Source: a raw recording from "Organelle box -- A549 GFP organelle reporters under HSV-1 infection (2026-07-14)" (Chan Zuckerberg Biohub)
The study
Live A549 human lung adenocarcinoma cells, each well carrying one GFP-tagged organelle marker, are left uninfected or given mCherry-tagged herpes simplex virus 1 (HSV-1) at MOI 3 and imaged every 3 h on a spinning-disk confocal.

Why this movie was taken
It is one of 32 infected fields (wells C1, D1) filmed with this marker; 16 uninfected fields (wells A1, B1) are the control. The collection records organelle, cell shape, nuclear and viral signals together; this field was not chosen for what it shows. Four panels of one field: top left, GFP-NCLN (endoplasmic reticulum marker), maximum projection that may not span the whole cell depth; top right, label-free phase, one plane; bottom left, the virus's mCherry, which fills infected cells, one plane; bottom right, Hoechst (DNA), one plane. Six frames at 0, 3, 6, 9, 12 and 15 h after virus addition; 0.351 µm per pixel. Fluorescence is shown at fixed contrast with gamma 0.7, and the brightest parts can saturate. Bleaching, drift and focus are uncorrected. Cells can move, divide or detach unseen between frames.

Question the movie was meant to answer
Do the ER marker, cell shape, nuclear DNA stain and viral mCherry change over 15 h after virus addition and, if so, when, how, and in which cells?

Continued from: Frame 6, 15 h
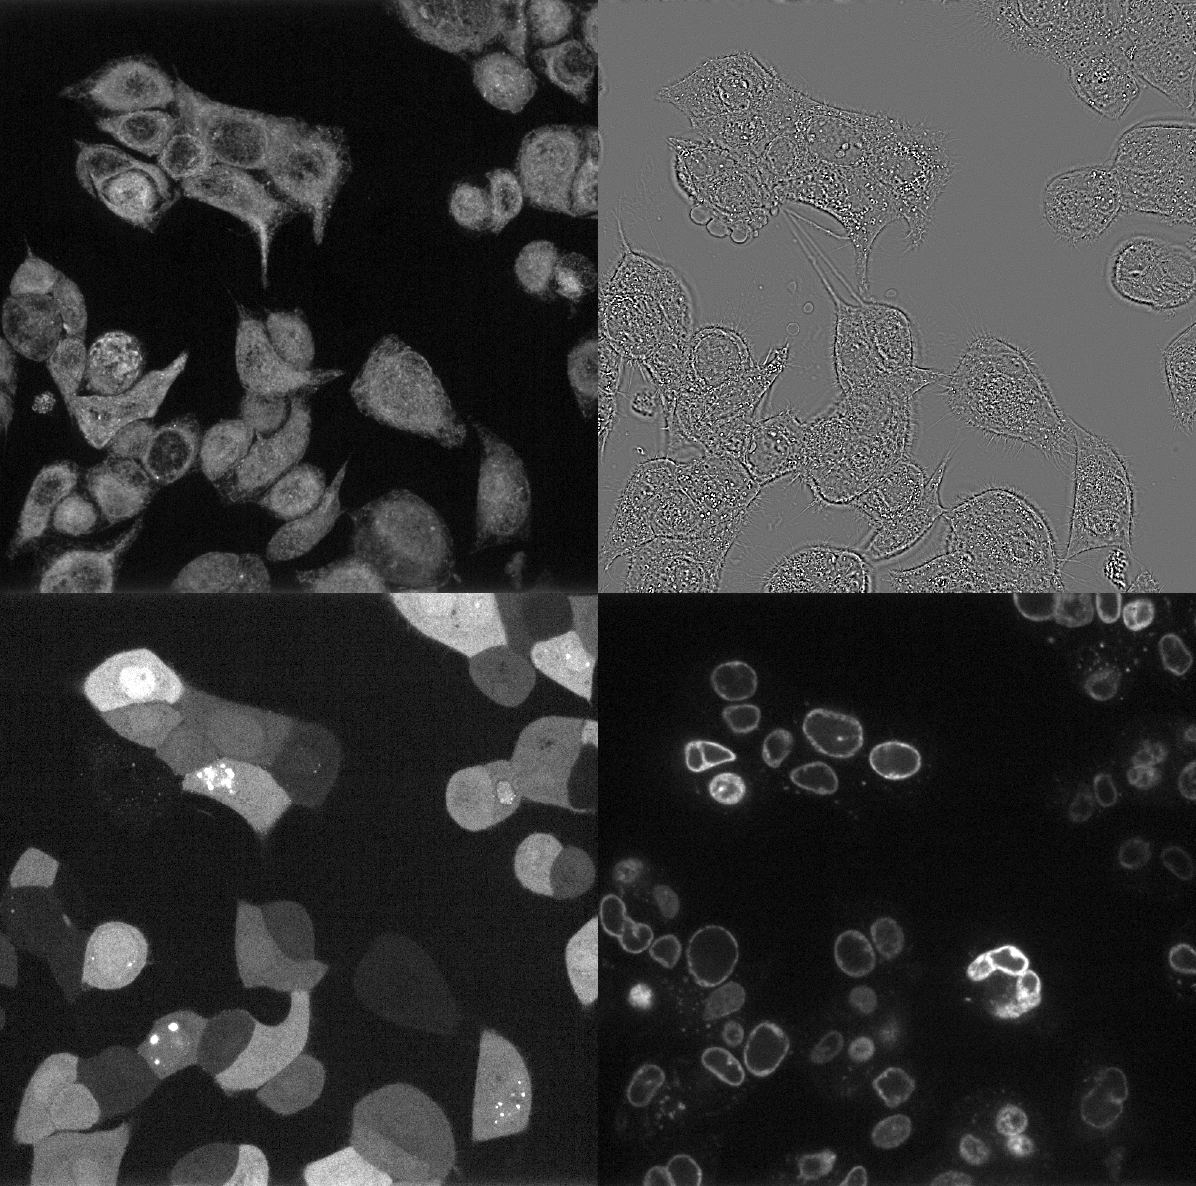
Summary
HSV-1 turns A549 nuclei into replication sites while the cells lose their spread, sheet-like form. At 0 h, nicalin marked a fine cytoplasmic ER network, nuclei had mottled chromatin and no cell expressed detectable mCherry. By 3 h one cell was faintly positive with a chromatin rim, and the sheet had begun to pull apart. Expression reached about a dozen cells at 6 h, roughly twenty at 9 h and most of the field by 12–15 h. This staggered onset fits differences in dose or in how quickly cells start viral transcription; late cell-to-cell spread remains possible. As cells switched on, mottled nuclei commonly became rims around cleared interiors, probably because viral replication compartments pushed host chromatin outward, as reported elsewhere (PMC6832731). Retraction was strongest from 3 to 9 h, nearly stopped by 12 h and left compact cells joined by thin tethers covering little over half their original area; uninfected fields spread instead. ER stayed cytoplasmic but came to overlie nuclei as cells rounded, and became coarsely patchy in one positive cell. A few cells apparently died, without evident mCherry.

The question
The movie, with its controls, answers much of it. Viral mCherry changes clearly: one cell at 3 h, most by 15 h. Nuclear DNA also changes clearly, from mottled to rimmed: in the first cell from 3 h, its neighbour between 3 and 9 h and the binucleate cell at 12 h. Rims like these were essentially absent from three uninfected fields over 15 h. Cell shape changes from 3 h, mostly in cells still lacking mCherry. Because uninfected fields gained cover while all three infected fields examined lost it, the retraction belongs to the virus-treated wells; rounding and broken contacts are known HSV-1 effects (PMC10317221). Whether each cell must itself be infected is not shown. Nicalin changes with shape: nuclei lose their dark ER-free outline here but stay dark in controls, probably because thicker cells stack ER above them. Within cells, its signal fell by about 40% by 15 h against 12–23% in controls, so bleaching explains only part; reduced host expression is a candidate, since HSV-1 shuts off host genes (PMC7925104). One field at 3 h intervals cannot settle exact order.

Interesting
1. Chromatin clears while mCherry is barely detectable: in the first cell's neighbour at 6 h and the binucleate cell at 12 h. Replication may run ahead of reporter accumulation, or the large cell may dilute it. I am moderately sure; stain ICP8 and label new DNA with EdU in faint cells, and repeat with a polymerase inhibitor.

2. At 15 h, a barely mCherry-positive cell in the upper island curves around a rounded, blebbing neighbour without diffuse mCherry, and its rimmed nucleus is wedge-shaped. This could be early cell-in-cell engulfment or simple crowding beside a dying cell. I am unsure; image membranes in 3D every few minutes and test a ROCK inhibitor and caspase reporter.

3. Bright mCherry bodies accumulate in a minority of positive cells. In one upper-island cell small ones are present at 6 h, multiply between 9 and 12 h and cluster by 15 h. They may be lysosomes storing mCherry, aggregates or engulfed infected debris. Their presence is clear, their identity unknown; co-label LAMP1, LC3 and capsids, and block lysosomal acidification.

